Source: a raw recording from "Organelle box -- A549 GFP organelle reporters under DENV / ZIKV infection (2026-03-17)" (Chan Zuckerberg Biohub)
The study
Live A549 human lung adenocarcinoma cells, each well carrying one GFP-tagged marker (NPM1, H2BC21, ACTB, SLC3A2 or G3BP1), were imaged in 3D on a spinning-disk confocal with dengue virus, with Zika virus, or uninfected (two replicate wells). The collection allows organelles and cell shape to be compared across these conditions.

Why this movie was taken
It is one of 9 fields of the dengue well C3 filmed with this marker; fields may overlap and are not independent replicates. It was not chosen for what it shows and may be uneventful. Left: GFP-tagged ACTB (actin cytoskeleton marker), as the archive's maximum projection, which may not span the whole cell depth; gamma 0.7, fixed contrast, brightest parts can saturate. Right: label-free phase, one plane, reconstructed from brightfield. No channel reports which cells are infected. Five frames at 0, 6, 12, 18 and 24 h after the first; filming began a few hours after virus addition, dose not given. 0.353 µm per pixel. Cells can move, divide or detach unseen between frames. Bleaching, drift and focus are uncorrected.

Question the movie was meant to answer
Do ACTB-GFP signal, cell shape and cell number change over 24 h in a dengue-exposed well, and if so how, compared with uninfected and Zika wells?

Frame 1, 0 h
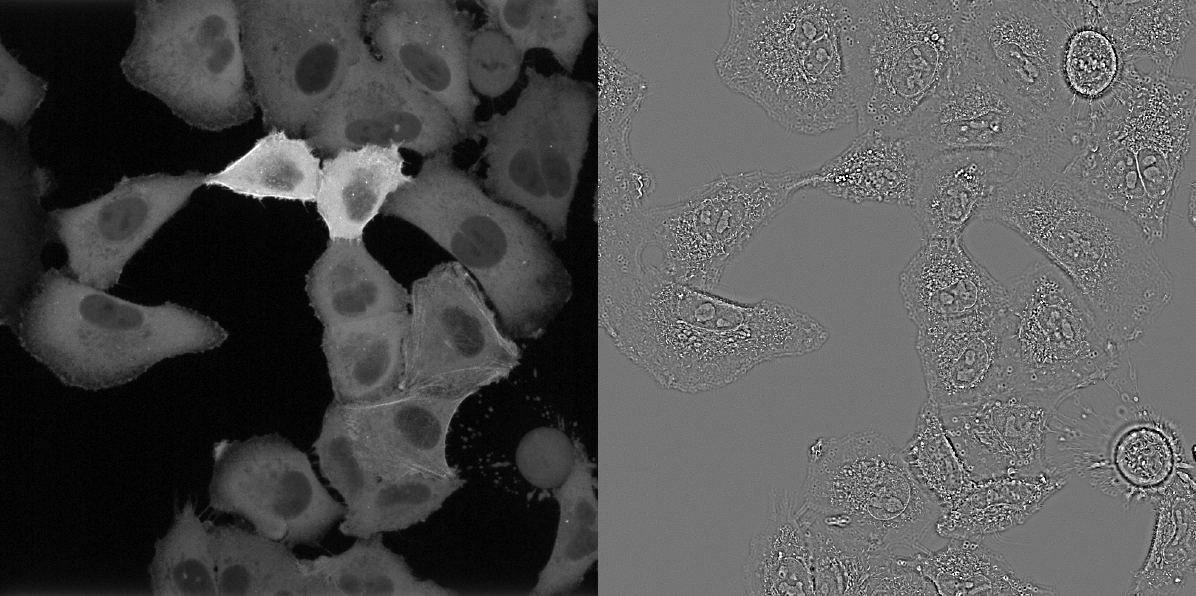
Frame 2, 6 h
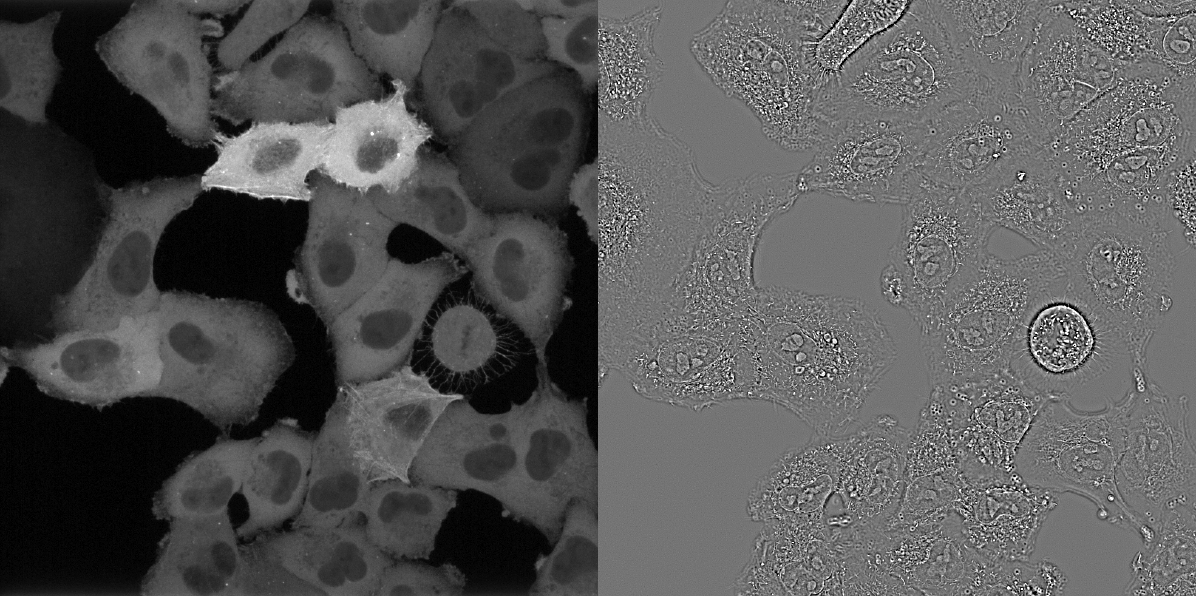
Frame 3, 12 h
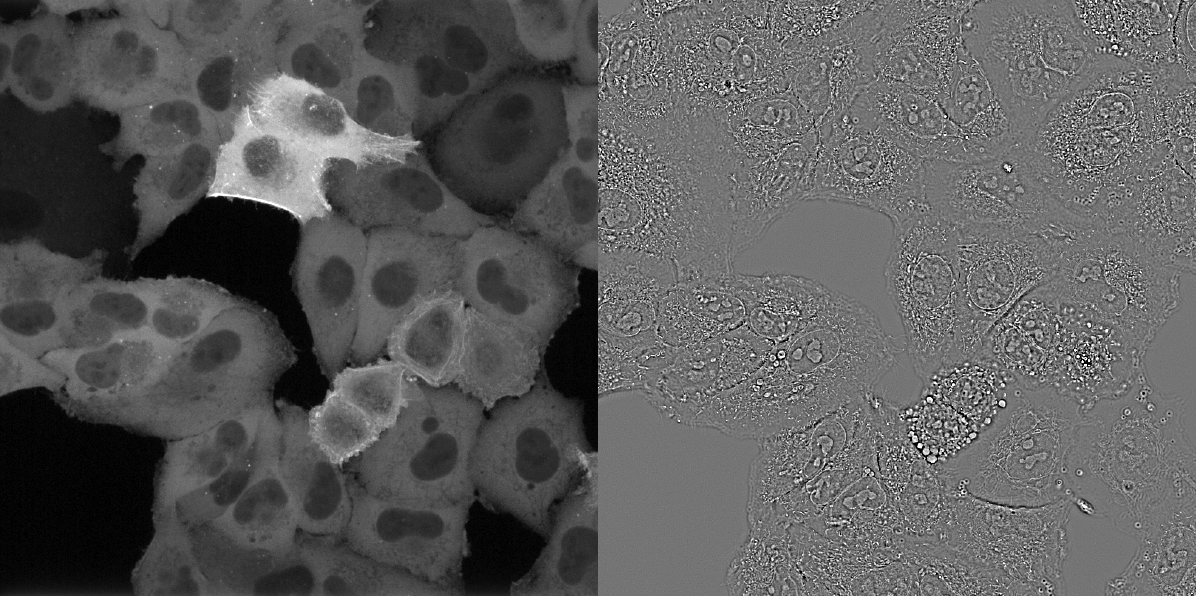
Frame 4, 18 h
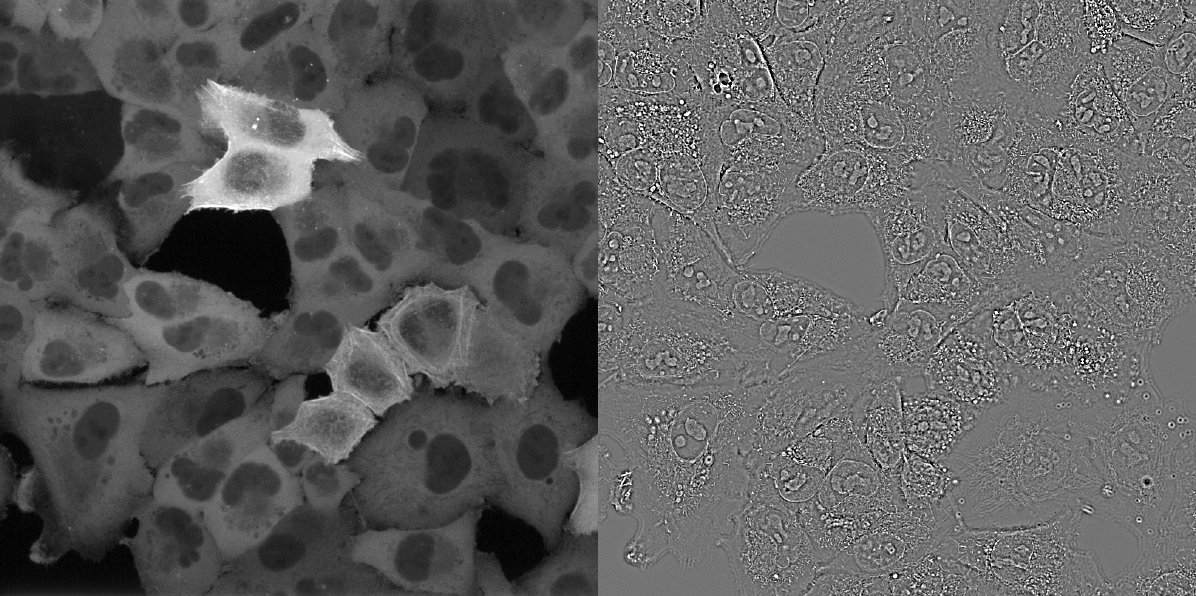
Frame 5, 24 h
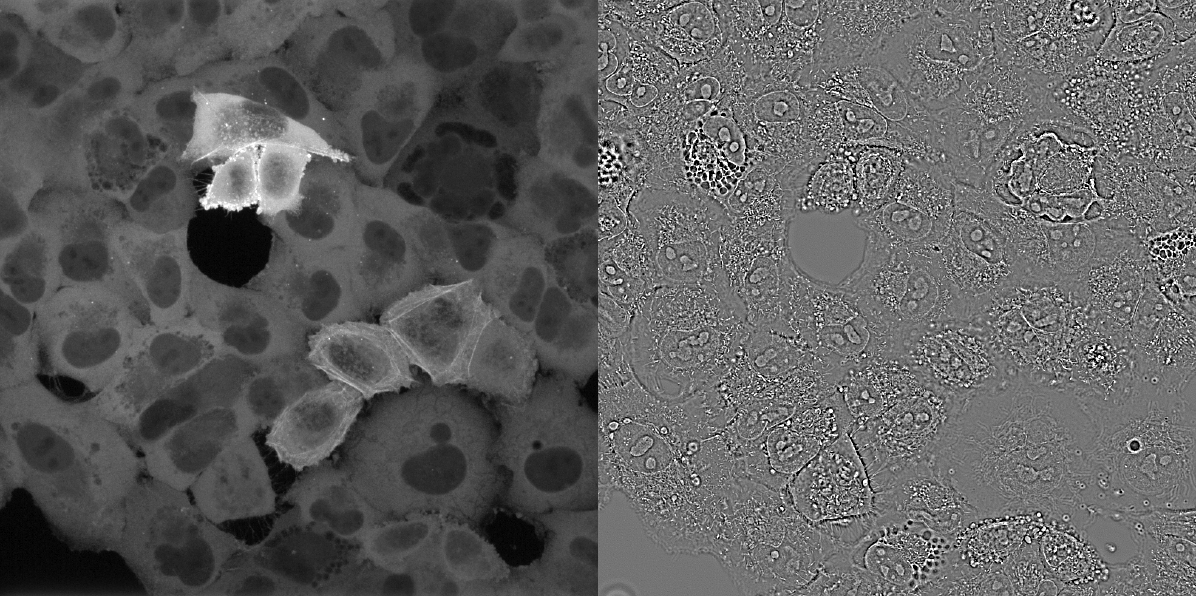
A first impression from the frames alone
Coarse actin-excluding, refractile vacuoles appear in scattered cells between 18 and 24 h while direct neighbours stay clear. Seen: at 24 h several cells carry clustered vesicles around the nucleus, dark in ACTB-GFP and high contrast in phase; at 18 h only smaller inclusions are obvious, and many touching neighbours remain clear. Earlier comparisons in the notes found coarse vacuoles in another dengue field and a Zika field but not in three uninfected fields. Known: flaviviruses remodel ER membranes, and Zika can induce large ER-derived vacuoles. Inference: the patchiness could reflect infected cells or unequally advanced infection, with membrane swelling preceding loss of actin organisation or adhesion. Lipid droplets, swollen endosomes or general stress remain possible, and no channel marks infection.

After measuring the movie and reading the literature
Dengue-exposed lung cells fill with fluid-like bubbles
At the last time point, about five cells in one dengue field, and some cells in a second dengue field and a Zika field, held large bubble-like compartments that none of three uninfected fields clearly showed; which cells were infected is unknown.

What could not be tested comes first: no channel marks virus, ER, lysosome or lipid, each virus has one well, and my cell counts were unblinded and without a segmented denominator. Cause and origin below are inference.

Seen: at 24 h about five scattered cells in this dengue-exposed field hold coarse compartments, while neighbours look ordinary by eye. Some are foamy, with rounded phase-dark cores of roughly 1-3 µm; one has a ring of lacunae around the nucleus, the largest 24 by 6 µm, with ACTB-GFP at 0.42 of the local median. GFP exclusion is present in 4 of 5; the left-edge cell shows none (1.01). Because ACTB-GFP is largely diffuse here, the holes show excluded cytoplasm rather than a specific actin change.

Compact phase-dark objects rise from 125 at 18 h to 270 at 24 h; the other virus fields reach 161 and 229, and three uninfected fields 46-91. Clusters at 24 h are 27, 17, 29 against 2, 2, 5. Evidence on the other side: scores overlap before 24 h, un1_8 matching the virus fields; the strictest cluster setting fails (0, 2, 0 against 0, 0, 0); DENV8 is weak in the dense-window test (1, controls 0); un2_7 has a cell with small inclusions at 18 h; ZIKV5 GFP exclusion is weak (0.93-0.94).

Could processing produce it? A maximum projection fills holes from cytoplasm above or below and so hides vacuoles rather than creating them, unless it misses part of the cell; overlap may explain the left-edge cell. Phase is one plane, so vacuoles outside it are missed, in controls too. Reconstruction sets the phase sign and can exaggerate edges, and display clipping limits the extremes, but controls share it and un1_8 is equally sharp. Six-hour sampling means 'between 18 and 24 h' is when it became visible in the field, not timed onset per cell.

Best explanation: late flavivirus vacuolation, possibly of ER. Rivals still open are swollen endosomes or macropinosomes and a soluble or well effect. The movie cannot show that vacuolated cells are infected, nor that swelling precedes actin loss or detachment.

The record has no paper. The nearest paper opened, PMC7508361, reports paraptosis-like vacuolation of Zika-infected human myoblasts; the central Zika paper was unreadable. Left as new is only live coarse vacuolation in a dengue-exposed A549 well. Staining for antigen with ER and LAMP1 markers, blind, in replicate wells would decide it.

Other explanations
1. Swollen endosomes, lysosomes or macropinosomes, about 30% as vacuole origin. For: fluid-like and GFP-poor; drug-treated A549 do this. Against: nothing measured here. Untested.
2. Bystander, cytokine, inoculum or well effect, about 25%. For: one well per virus; dengue-exposed blood monocytes vacuolate with TNF-alpha. Against: seen in two virus wells and neither control well, late and patchy. Untested.
3. Crowding, imaging stress or ordinary variation, about 8%. For: un2_7 has a cell with small inclusions and un1_8 scores high earlier. Against: coarse form absent in three uninfected fields filmed the same way.
4. Lipid droplets, about 4%. Against: foam is phase-dark and lacunae reach 24 µm. No lipid stain.
5. Lacunae as gaps at cell borders rather than vacuoles: possible for individual ones. Against: GFP about 110 (0.42 x about 270) against 18 in a real gap, with bright phase rims inside one cell outline.
6. Focus or contrast artefact, about 2%. Against: un1_8 phase sharpness (103.0) equals the virus fields (103.8-105.6) at 24 h.

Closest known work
Nearest opened: PMC7508361 (passages): Zika in human myoblasts gives caspase-independent, paraptosis-like vacuolation at 48 h. Same: flavivirus, strong vacuolation. Differs: Zika not dengue, muscle not A549, TEM and proteomics with infection established. What is left as new is only dengue-exposed A549 seen live with a cytoplasmic label, with infection unproven.
PMC9555206 (opened, passages): Zika vacuoles in neural progenitors.
PMC6971992 (opened, passages): review of Zika ER vacuolation and paraptosis.
PMC11496782 (opened): label-free live phase of JEV-infected Vero at 24 h; large dark perinuclear ovals interpreted as convoluted membranes. Differs in structure and optics.
PMC8121593 (opened, passages): dengue-exposed blood monocytes vacuolate at 24 h with TNF-alpha.
PMC9267113 (opened, passages): drug-induced A549 methuosis.
PMC9640912 (opened; no match for vacuol, A549, dilat, cyst, collapse): live ER reporter in dengue.
PMC5470047 (Monel 2017, Zika vacuolation): tried, not in the open collection; it may compare viruses, unread.
PMC3966871 (title and abstract only): dengue proteomics in A549.

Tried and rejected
A first detector gave no output and was replaced. Phase-dark area alone is not specific: edges, mitotic cells and debris trigger it. At 18 h DENV8 and ZIKV5 score in the window test (20 and 7), but DENV8 then holds two blebbing cells, so I claim no 18 h onset there. DENV8 falls to 1 window at 24 h although foamy cells are visible; large irregular vacuoles are a likely but untested reason. Precursor tracing: the ring cell lies where a dim cell with two nuclear profiles and no lacunae sat at 18 h, identity inferred. No significance test: three against three nested fields. Per-cell fractions and blind scoring not done. ZIKV_4, DENV_2, DENV_4 and uninfected2_0 not opened (five-movie limit).

